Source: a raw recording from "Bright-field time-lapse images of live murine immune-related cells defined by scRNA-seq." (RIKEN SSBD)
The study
The depositors filmed single live mouse cells, then isolated each with an automated cell picker and assigned its type by single-cell RNA sequencing. One set covers three cell lines (T cell, leukemia, hematopoietic progenitor); the other covers primary CD4+ T, CD8+ T and B cells from blood.

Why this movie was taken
It is one of many recordings in a collection pairing label-free movies with sequencing-defined cell types, and was not chosen for a particular event. This cell was typed as the hematopoietic progenitor line; the three lines were apparently imaged as a mixture (inferred from the file name). Greyscale bright field, one focal plane, 20x objective, Nikon Ti2-E. Brightness is optical contrast and depends on focus; there is no reporter. 30 frames, 1 min apart, 0 to 29 min. The field is 32 x 32 µm, enlarged 4x to 0.08 µm per pixel, with fixed contrast and no averaging. The crop appears re-centred on the cell in each frame (inferred), so travel across the dish cannot be read. No treatment, stimulus or control is recorded; medium, temperature and substrate are unknown.

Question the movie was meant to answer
No specific question is stated; what do the cell's outline, size and internal texture look like over 29 min, and do they change?

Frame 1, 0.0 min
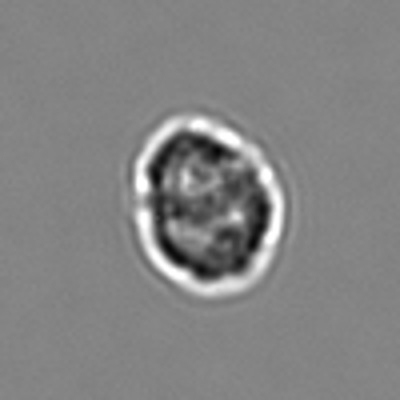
The system is one mouse hematopoietic progenitor-line cell, a blood precursor type that typically grows in loose suspension. Such cells generally hold a large nucleus inside a thin layer of cytoplasm packed with mitochondria, ribosomes and vesicles. An actomyosin cortex under the plasma membrane sets their shape: cortical tension pulls the cell toward a sphere, while local actin assembly or cortical weakening can push out ruffles, blebs or a leading edge. With no reporter or recorded stimulus, the movie can only ask how this cell's unprompted shape, size and internal organisation behave over 29 min, as a label-free counterpart to its RNA identity.

At the start the cell is compact and apparently intact, about 12 by 15 µm including its refractive rim. It is slightly elongated and gently angular rather than perfectly round, so cortical tension probably dominates but is not uniform. No long protrusion or cleavage furrow is visible; the rim's interruption on one flank could be a small local membrane irregularity or a focus effect. The mottled interior indicates organelles and nuclear structure of differing refractive index, but the nuclear boundary cannot be assigned confidently. The continuous, sharp edge and textured contents suggest a living cell, though one frame cannot establish viability, motility or cell-cycle stage.

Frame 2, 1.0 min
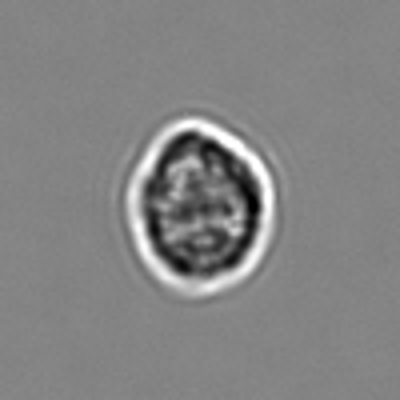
The cell keeps its overall size but subtly reshapes within a minute, which suggests a cortex being remodelled around a roughly constant volume. It still measures about 12 by 14-15 µm, but its outline has shifted from a gently angular oval to an egg shape, with one blunt, narrower end beside a flattened flank. A small local difference in actomyosin tension could do this, though so could a slight roll of a loosely attached cell. No bleb or leading edge has formed.

The rim's interruption has closed, so it was a transient membrane irregularity or a focus effect rather than lasting damage. Inside, the mottling is rearranged, and an oval, ring-like feature now stands out near the broader end. Organelles probably shifted through cytoplasmic motion, but rotation or a small change in focal height would also bring different structures into view. The ring therefore cannot be called a vacuole or nucleolus.

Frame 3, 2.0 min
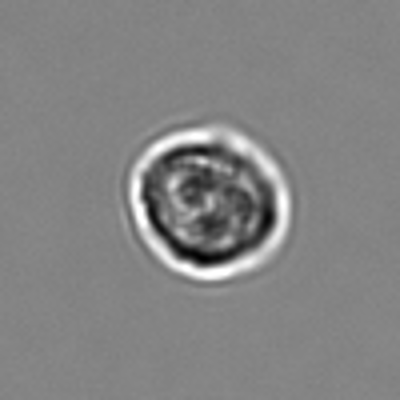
The cell has lost most of its elongation and is now nearly round, at about 12.5 by 13 µm compared with 12 by 14-15 µm a minute ago. The blunt narrow end has been drawn in while the cell widened slightly, as expected if cortical actomyosin tension evened out and pulled a relaxed pole back toward a sphere. The projected area falls only slightly, so volume loss need not be involved. A roll that tips the long axis toward the viewer would look much the same, and both may contribute.

The interior now shows curved bands around a rounded central region about 7 µm across that contains several dark patches. This could be the nucleus with dense chromatin or nucleoli, but a new orientation or focal level could also produce the pattern. The oval ring seen earlier cannot be traced. A faint break with a slight bulge has appeared in the rim, so such irregularities recur; no growing bleb or furrow is visible.

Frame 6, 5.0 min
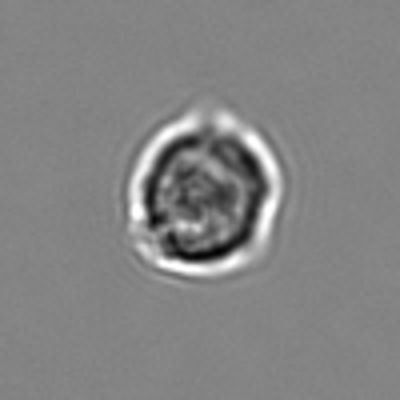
The cell is cycling between extending and rounding up within a minute or two, so its cortex is probably being locally loosened and re-tightened rather than settling. By 3 min it had pushed out a blunt, tapered end and reached about 15 by 12 µm. Granular cytoplasm filled this end, unlike a thin, organelle-poor lamellipodium or a fresh, clear bleb. By 4 min the cell had drawn it in, leaving a smooth oval of about 13.5 by 12 µm, which suggests renewed actomyosin tension.

At 5 min the cell has two new irregular sites: a small peak at one pole, and a rough patch on a flank where mottled material interrupts both the rim and the dark band beneath. Small ruffles or early blebs are possible, as are out-of-focus folds. The opposite flank is slightly dented. Rolling may contribute, but these local deformations make it insufficient alone; the rounding at 2 min was therefore a brief phase. The mottled core persists, still not securely nuclear.

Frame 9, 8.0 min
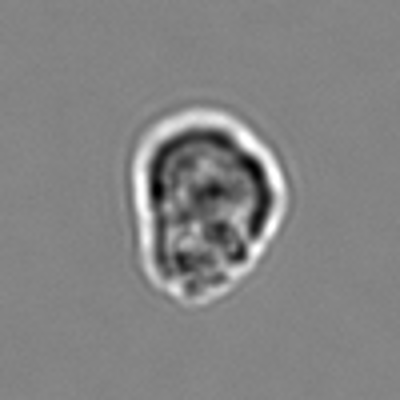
The cell has built one lasting extension at a single pole, so its cortex is now probably polarised rather than only flickering. The rough flank patch of 5 min appears to be where this began: by 6 min that end carried shallow lobes outside a bright line, resembling small blebs or ruffles. By 7 min it had become a broad, granular wedge, and at 8 min it remains, as a blunter tip. The cell is now about 16 by 12 µm. Its opposite end stays smooth and rounded, the earlier peak there having gone.

One explanation is that weakened cortex let membrane lift, then pressure drove organelle-filled cytoplasm into the gap; actin-driven ruffling could also contribute. The dark-centred core stays in the rounded half, making a nucleus more plausible, with coarse granules gathered in the extension. Without travel information, this end could be a front or a trailing uropod. Its persistence modifies the earlier picture of rapid extend-and-round cycling.

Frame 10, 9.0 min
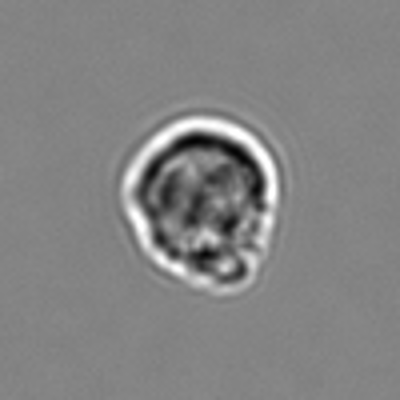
The cell is drawing in most of its extension while keeping the same pole active, so its polarity outlasts the protrusion itself. Its length has dropped from about 16 to 14.5 µm at nearly unchanged width, and the broad wedge has shrunk to a small lobe set toward one side. Renewed actomyosin contraction at that end probably pushed cytoplasm back into the body, although tilting could account for some of the shortening.

The remaining lobe holds a bright spot about 1 µm wide, partly ringed by dark material. It could be a small bleb, a folded ruffle seen end-on, or a vesicle such as a macropinosome; one focal plane cannot separate these. The flank beside it is newly rough, with mottled material breaking up the dark band, so cortical remodelling has probably spread or shifted sideways. The opposite side remains smooth. The core's single dark centre is now several patches, consistent with a nucleus viewed at another angle or focus, but not proof of one.

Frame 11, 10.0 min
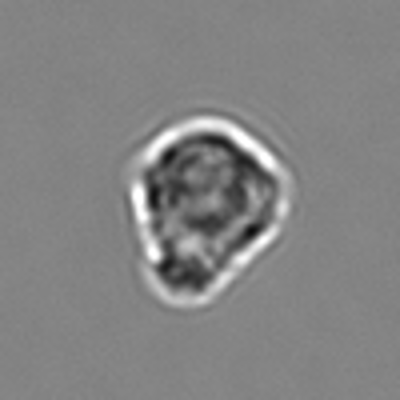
The cell has pushed out the same pole again, so this site is probably cycling between cortical release and contraction rather than retracting for good. The small side-set lobe has given way to a broad, blunt taper packed with dark granules. The cell is slightly longer and wider, at about 15.5 by 13 µm. The tip lies to the other side of the long axis, so the active patch may have wandered along the cortex, or the cell may have turned slightly. The bright spot is gone, which favours a brief bleb or fold over a lasting vesicle, although a vesicle could have left the focal plane.

The rough flank has become a nearly straight edge, and the body is now kite-shaped, with a corner on each side where the rim fades. Taut cortex between locally pushed-out or weakly anchored points could produce this, and thinner or out-of-focus edges would explain the fading. The previously smooth body is therefore deforming too. The rounded, patchy core, about 6-7 µm across, remains in the broad half, continuing to favour a nucleus behind an organelle-rich extension.

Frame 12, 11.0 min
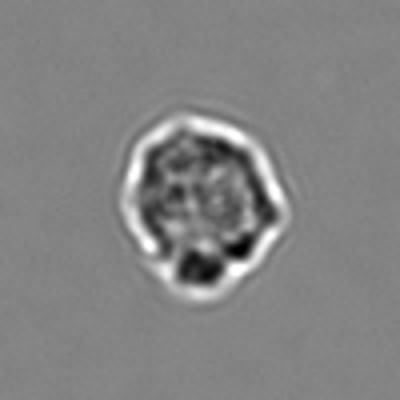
The cell is partly drawing its extension back into the body while keeping the same pole distinct, so the site is again in the contracting part of its cycle. The broad taper has shrunk to a short, blunt knob, and the flank that was straight now bows outward. Overall size is nearly unchanged, at about 15 by 13.5 µm, so cytoplasm was probably redistributed rather than lost. The rim is thickened and bent inward on both sides of the knob, perhaps a contractile cortical collar at its base or folded membrane left by retraction; it is too local to suggest a cleavage furrow.

The granules in the tip have given way to a compact dark mass about 3-4 µm wide, with a smaller one beside it. Organelles may be crowded there, but a change in focal height could deepen this contrast. One side corner has smoothed out, another persists nearer the knob, and a new one marks the opposite end, so cortical deformation extends beyond the active pole. The patchy core is now less distinct, leaving its identity as the nucleus unconfirmed.

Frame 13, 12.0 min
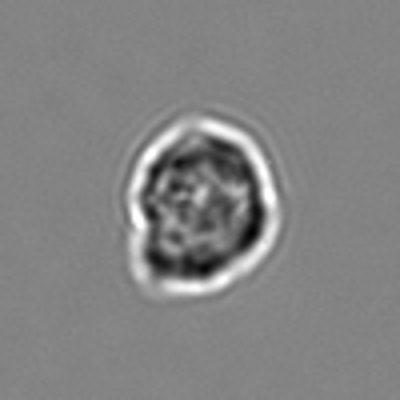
The cell is folding its knob back into the body, so the protruding pole is being absorbed by broadening rather than pinched off. The narrow knob has become a wide, shallow shoulder, and its compact dark mass now lies spread as a band beneath the membrane. Crowded organelles probably moved back as the neck opened, though a focus change could redraw these dark patches.

The inward bend has smoothed out on one side of the former knob and survives on the other as a shallow notch, with a faint-rimmed corner beyond it. A collar that opens on one side fits local cortical folding or uneven contraction, and further weakens any cleavage reading. The side corner has relaxed into a curve, while the one at the opposite end persists.

The cell now measures about 14.5 by 12.5 µm. This smaller outline may mean it became taller or tilted, rather than lost volume. The mottled core is again rimmed by dark material, compatible with a nucleus but not proof.

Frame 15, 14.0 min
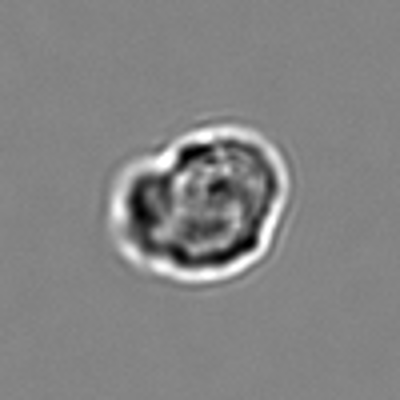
The cell has re-extended its active side, so the absorption described at 12 min was only a brief pause. The faint-rimmed corner beyond the notch became a small knob around a compact dark mass by 13 min, then by 14 min a broad lobe projecting about 3-4 µm. Its dark, uneven filling suggests cytoplasm and organelles entered through a widening base, probably driven by pressure at a weakened patch of cortex. The notch persists on one shoulder only, consistent with local tension or folding rather than a cleavage furrow.

At 13 min the opposite end also swelled into a smooth dome, paler inside than the knob and so more bleb-like, but it had merged into a rounded contour a minute later. The two ends therefore behave differently: one bulge was transient while the other enlarged. The long axis has also turned, so rolling may contribute. The patchy, rounded core remains in the main body, bordered by a bright arc facing the lobe, which favours a nucleus too large or stiff to follow.

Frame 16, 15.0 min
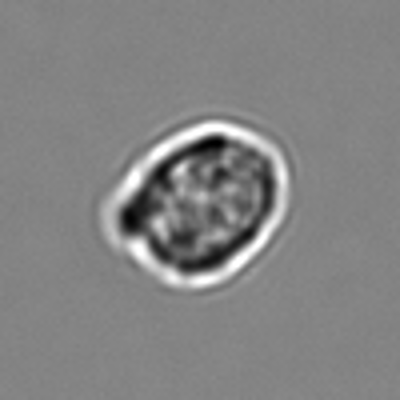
The cell has taken most of its broad lobe back into the body within a minute, so the active side has returned to the contracting part of its cycle. What remains is a small corner about 2 µm wide, filled by a compact dark mass under a faint rim. Cytoplasm was probably squeezed back as cortical tension recovered, leaving organelles crowded at the last undrawn patch, although focus could deepen that contrast.

The shoulder notch has opened into a long, nearly straight flank, while the rim now bends inward on the other side of the corner. A fold that disappears on one shoulder and appears on the other fits shifting local contraction, and again argues against a furrow. The cell remains about 15 by 12 µm, so no volume loss is implied.

The bright arc facing the lobe is gone and the mottling fills most of the body. The arc therefore may have marked the lobe's base or a focal effect, weakening my use of it as evidence for a nuclear edge.

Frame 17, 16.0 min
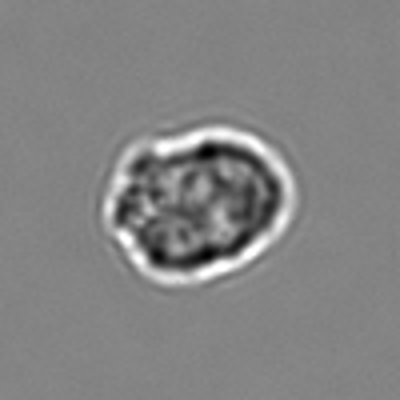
The cell has reopened its active pole along a broad front, so the contraction seen at 15 min has again reversed within a minute. The small corner is now a blunt, slightly lobed edge about 6-7 µm wide, with a faint-rimmed bump at one side. The compact dark mass has given way to scattered granules and bright spots, as if crowded organelles spread out when cytoplasm re-entered. A cortex released at several neighbouring patches would produce this, though ruffling or a focus change could contribute.

The long, straight flank now bends inward behind the bump, and the opposite flank has a shallower dent farther back. These offset, gentle bends fit uneven cortical tension better than a cleavage furrow. Overall size is still about 15 by 12.5 µm, favouring redistribution over swelling.

Inside, curved bands replace the finer mottling, one running parallel to the smooth end. This could be a nuclear edge, but rotation or focus could also reveal it.

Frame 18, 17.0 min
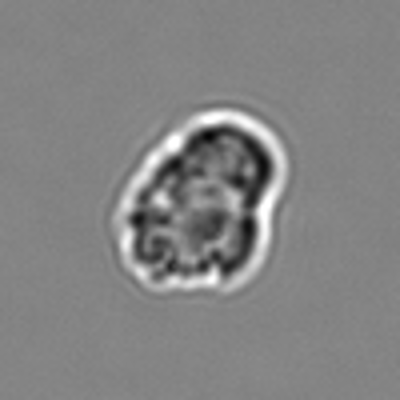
The cell has developed a shallow waist that sets a smooth, rounded cap apart from a broader, granular active end. Within a minute the flank on one side of the waist has bent inward by about 0.4 µm, while the opposite flank shows only a faint kink. Stronger cortical contraction on one side, with bulging on either side of it, could produce this, probably deepening the gentle dent already on that flank at 16 min. The whole cell has also turned by about 45 degrees: its outline and its internal texture shift together, and after allowing for that the granular end and the smooth end are the same two poles as a minute ago. The bend is deeper than those at 16 min but no deeper than the notches at 13-14 min, and its lopsidedness gives no firm evidence of cleavage.

The active end has widened into a blunt, scalloped edge with dark granules crowded beneath it and a small curled structure in one corner, perhaps a membrane fold or vesicle. Length is about 16 µm, so shape change need not mean growth. A blurred dark patch now lies on the active side of the waist, weakening the idea that the nucleus stays confined to the smooth half.

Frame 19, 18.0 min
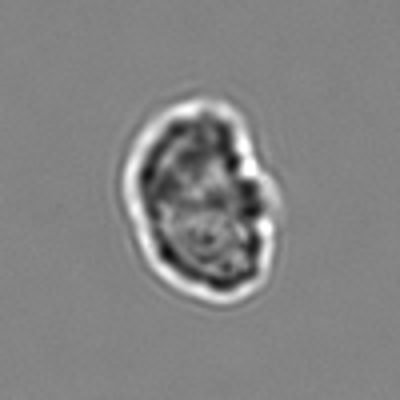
The cell has not let go of its one-sided constriction but has turned with it, while activity has slid from its granular end onto the neighbouring flank. Outline and internal texture again shift together by about 46 degrees in the same sense as the minute before. Once that is allowed for, the inward bend of 17 min is the first of two bright kinks on the rough flank, still about 0.5 µm deep, so local contraction or a membrane fold has lasted at least a minute at one place on the cortex. The cell is otherwise a smooth-backed oval, about 16.5 by 12 µm. Its scalloped edge is gone and both ends are rounded; the opposite flank shows no matching bend, so cleavage remains unsupported.

Between the two kinks the cell carries a shallow, faint-rimmed bump about 4 µm wide, with dark masses crowded just beneath it. Membrane may be lifting over a weakened patch of cortex while organelles press in behind, as in an early bleb, but a ruffle or fold is possible. Because turning is accounted for, the quiet granular end and the new flank bump probably mark a real sideways shift of the active site.

A rounded region with one small dark spot and concentric bands now fills the half farther from the smooth cap. It could be the nucleus with a nucleolus, though it cannot be traced from the earlier dark patch.

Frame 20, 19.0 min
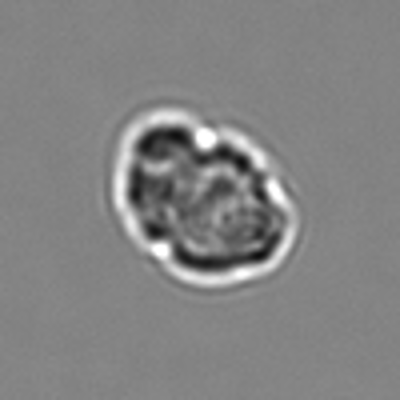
The cell now shows a kink on both flanks of its waist, but the pinch is very uneven, so cortical contraction probably remains mostly local. The deeper notch, about 0.6 µm, is the same one seen since 17 min, carried round as the cell turned by a further 40 degrees or so. The kink on the smooth flank is new and barely indents the outline. About 9-10 µm separates the two bright kinks, between a smaller rounded cap and a broader body. The whole cell remains about 16.5 by 12 µm, so this is reshaping without clear shrinkage.

The 18 min bump has widened to about 7 µm beside the persistent notch, with dark organelles still beneath it and a firmer rim, as when cortex reassembles under a bleb. The cap on the other side of that notch is the pole that was smooth at 16-17 min; the formerly granular end now belongs to the broader body.

Unequal depth, unequal parts and no resolvable chromosome separation favour an amoeboid-type constriction, but division is not excluded. The mottled region with its small dark spot turns with the cell and stays in the larger part, so it is probably a real structure, possibly the nucleus.

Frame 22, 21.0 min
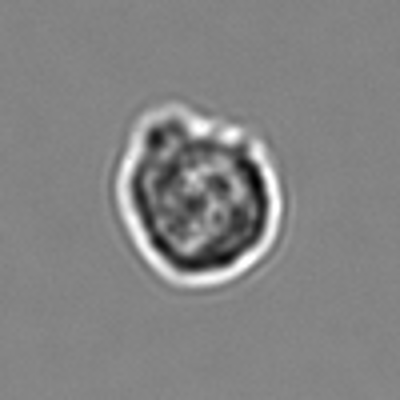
The cell has opened its waist and drawn back toward a rounder body, so the constriction was probably a passing cortical contraction rather than committed cleavage. By 20 min the fresh kink had opened into a nearly straight flank while the older, deeper notch persisted, and the cap had narrowed to a knob. By 21 min the cell measures about 14.5 by 13 µm, with no neck and no separate halves. Recovered tension probably squeezed cytoplasm out of the cap, although tilting could also shorten the outline.

Remodelling is now concentrated around that former cap. A knob about 4 µm wide holds a compact dark spot, perhaps organelles left behind in retraction, next to a faint rim with two bright indentations that could be folded surplus membrane. With the turning of 16-19 min taken into account, this knob sits at the pole that was smooth then, roughly opposite the earlier granular end. The cell has therefore probably exchanged its active pole rather than kept one. A tiny faint-rimmed bump, bleb-like, was visible on the far side at 20 min but cannot be traced now.

The mottled core fills most of the rounded body and shows several dark spots. Nucleoli or dense chromatin would fit, but overlying organelles could look the same.

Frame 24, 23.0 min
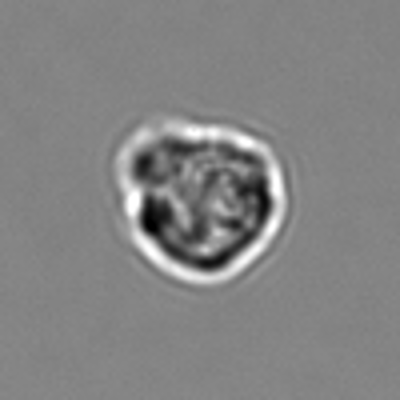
The cell is broadening its knob into a low lobe while its body stays rounded, so the active site has probably changed from a narrow remnant into a wider patch of loosened cortex. At 22 min the knob's rim was faint and the flank beside it beaded, as thin or wrinkled membrane over a remodelling cortex would look, though defocus could contribute. By 23 min the knob is a faint-rimmed lobe about 6 µm across.

The bright indentations on one shoulder have filled out into a smooth curve, while a sharp notch has formed on the other, with dark masses on either side of it. Local contraction or folding has probably switched sides, as it did at 15 min, and the lobe's shift along the outline suggests some turning too. No opposing notch accompanies it, so the two-sided waist has not returned.

The cell is now about 13.5 by 13.5 µm. Its dark spots have given way to curved bands, so I cannot follow them as nucleoli.

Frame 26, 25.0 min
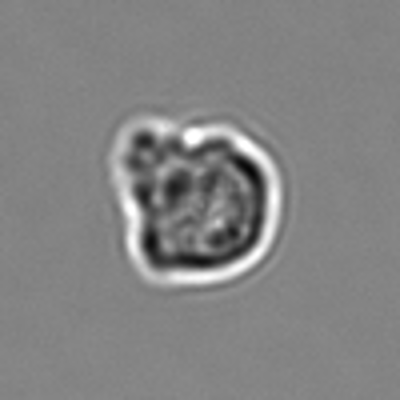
The cell has turned its low lobe into a distinct, organelle-filled protrusion, with cortical contraction or folding again switching shoulders. By 24 min the earlier sharp notch had flattened into a nearly straight flank and the lobe blended into an angular body. A minute later a deep, bright notch, perhaps a tight membrane fold, cuts in on the opposite shoulder, with only a shallow bend on the first. Dark granules occupy the faint-rimmed lobe, so cytoplasm probably flows into weakly held cortex while its base tightens unevenly. The lopsidedness and small lobe give no firm evidence of cleavage.

A small rim gap with a faint bump, away from the lobe at 24 min, had closed by 25 min, possibly a brief bleb or defocus.

One dark spot beside a bright one in the core keeps nearly the same place from 23 to 25 min. That argues against much rolling, so the notch's switch is probably real remodelling. The spot could be a nucleolus or an organelle. Size remains about 13.5 µm across, or 15 µm through the lobe.

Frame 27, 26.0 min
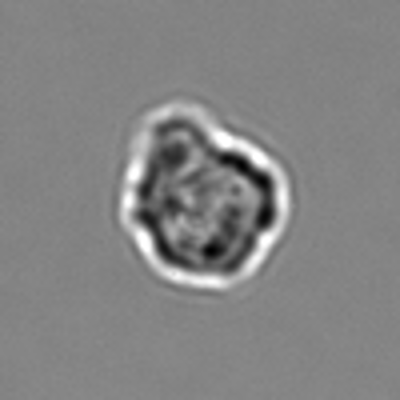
The cell is smoothing its protrusion back into the body while cortical deformation spreads to the side that had stayed rounded. The deep notch has opened into a shallow bend, and the lobe has become a broad, blunt shoulder, so tension at its base probably relaxed or a tight membrane fold opened. A continuous dark band now lies beneath the lobe's faint rim, compatible with a firmer cortex reassembling there. One blurred dark patch replaces its separate granules; organelles may have moved or left focus.

The formerly smooth back has become angular, with flattened stretches between blunt corners, as uneven cortical tension would produce.

Lobe, notch, one body corner and probably the dark core spot have all shifted the same way around the cell, by roughly 20-40 degrees. In-plane turning fits better than new sites forming, although the spot's identity is uncertain. Turning alone cannot open the notch. Size remains about 13.5 by 15 µm, favouring redistribution over volume change.

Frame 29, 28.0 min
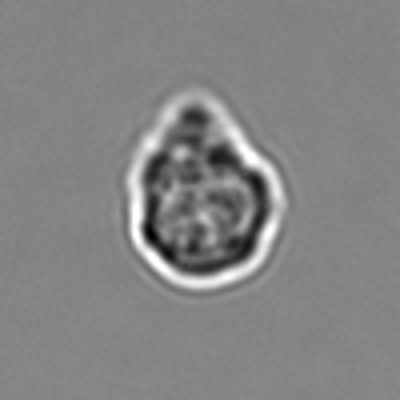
The cell has turned its blunt shoulder back into a protrusion, so the retraction at 26 min was only a pause at a site that stays active. By 27 min the shoulder had widened into a faint-rimmed dome about 7 µm across, with a sharp, bright indentation at one edge and a shallow bend at the other. A minute later it was a taper about 4-5 µm long, with both bends softened. Pressure probably bulged weakened cortex first, then cytoplasm followed as the base narrowed unevenly; actin-driven extension is also possible. Dark patches in the taper suggest organelles entered it.

The opposite end sharpened into a corner at 27 min, then rounded again, so only one pole sustained its deformation. The cell is now about 15.5 by 12.5 µm, narrower than at 26 min but no longer, and its projected area is unchanged within a few percent. The taper was therefore shaped mainly by drawing in the base and flanks around it, which favours redistribution over growth.

A rounded, mottled core remains behind the taper, again compatible with a nucleus. The dark core spot is probably still present but fainter, so its identity remains open.

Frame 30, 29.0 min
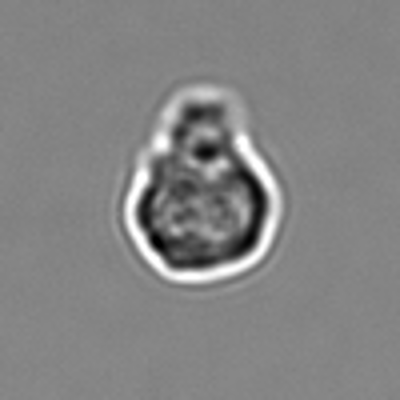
The cell is widening its pointed taper into a blunt, organelle-filled knob without lengthening overall, so pressure is probably now spreading the loosened cortex sideways rather than driving it farther out. The knob is about 6 µm wide and keeps a faint rim, while bright bends on both sides mark a base of similar width. One bend has moved toward the tip as its flank straightened, perhaps because the cortex there tightened. Beside the other, a small faint-rimmed step interrupts the edge, either an early bleb or a fold. The small cap and lack of resolvable chromosome separation still favour an amoeboid-type constriction over division.

A compact dark spot about 1.5-2 µm wide now sits at the base, possibly the shoulder's dark mass moved inward, or a vesicle coming into focus. The rounded core stays behind it, but the dark core spot can no longer be followed.

Size is still about 16 by 12.5 µm. Over 29 min the cell has repeatedly remodelled its outline without sustained growth or completed division; nuclear identity and migration remain unresolved.

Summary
A hematopoietic progenitor's shape reflects a balance between actomyosin tension, which rounds the cell, and internal pressure or actin assembly, which pushes out loosened cortex. Here that balance was never steady. The cell began as a compact, slightly angular oval (0 min), nearly rounded at 2 min, then cycled between extending and rounding. From 6 to 8 min it built a granular extension at one pole, drew most of it in at 9 min, and repeatedly re-extended and retracted an active side through 16 min (only a small dark-filled corner remained at 15 min). A one-sided waist formed at 17 min and its notch persisted to 20 min while the whole cell turned by about 130 degrees between 16 and 19 min; a shallow second kink faced it only at 19 min. The waist was gone by 21 min without division. The cap it set apart, the formerly smooth pole, became a knob, and from 23 min that side cycled through retraction and regrowth into a blunt, organelle-filled knob at 29 min. Local cortical release and contraction probably drove this; neither actin nor myosin was imaged.

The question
The movie answers clearly for outline, partly for size, and weakly for internal texture. The outline changes strongly within single minutes: compact at 0 min, small-lobed at 9, cornered at 15, rounded with a knob at 21, and pear-like at 29. Length and width stay within about 13-16.5 by 11.5-14 µm, but projected area is not flat: it averages about 128 µm² over 0-6 min, reaches about 150 µm² at 16-20 min, falls to 136 at 23 min and then stays mostly at 141-146, ending at 137. Flattening, tilting or swelling could each do this, since height and volume were not measured; there is no steady growth. The mottling rearranges throughout, and dark material repeatedly appears in protrusions, but rotation and focus can redraw such patterns. A rounded core, often behind the protrusion (9, 21, 29 min), is compatible with a nucleus but unproven. With travel removed, migration cannot be judged.

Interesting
1. The active pole appears to switch. Protrusions share one side until about 16 min, which probably turns slowly with the cell. Following outline and texture through the large turn of 16-19 min, the knob of 21-29 min arises at the opposite, formerly smooth pole. A leukemia-line cell filmed in the same collection instead kept a rounded knob and a thin ruffling edge at opposite ends in the frames examined, so stable polarity is recognisable by this method when present. Confidence is good for the 16-19 min turn, lower for earlier tracking. Test: myosin and ezrin reporters with faster, uncropped imaging; bleb growth takes tens of seconds (PMC9337749), so one-minute steps miss it.

2. The 17-20 min waist was mainly one persistent notch, with a second kink in a single frame. It could be a local amoeboid contraction or an abandoned division attempt; I favour the first, because another progenitor cell in the collection repeatedly formed similar lopsided waists and stayed single. Test: DNA and myosin labels, with and without ROCK inhibition.

3. Compact dark material often lies in or beside protrusions (15, 21, 29 min), perhaps organelles trapped as cytoplasm retreats. In polarised T cells endo-lysosomes gather at the uropod (PMC13503823), but nothing here identifies this material or a rear. Confidence is low, because focus changes could mimic it. Test: three-dimensional imaging of mitochondria, lysosomes and the nucleus.

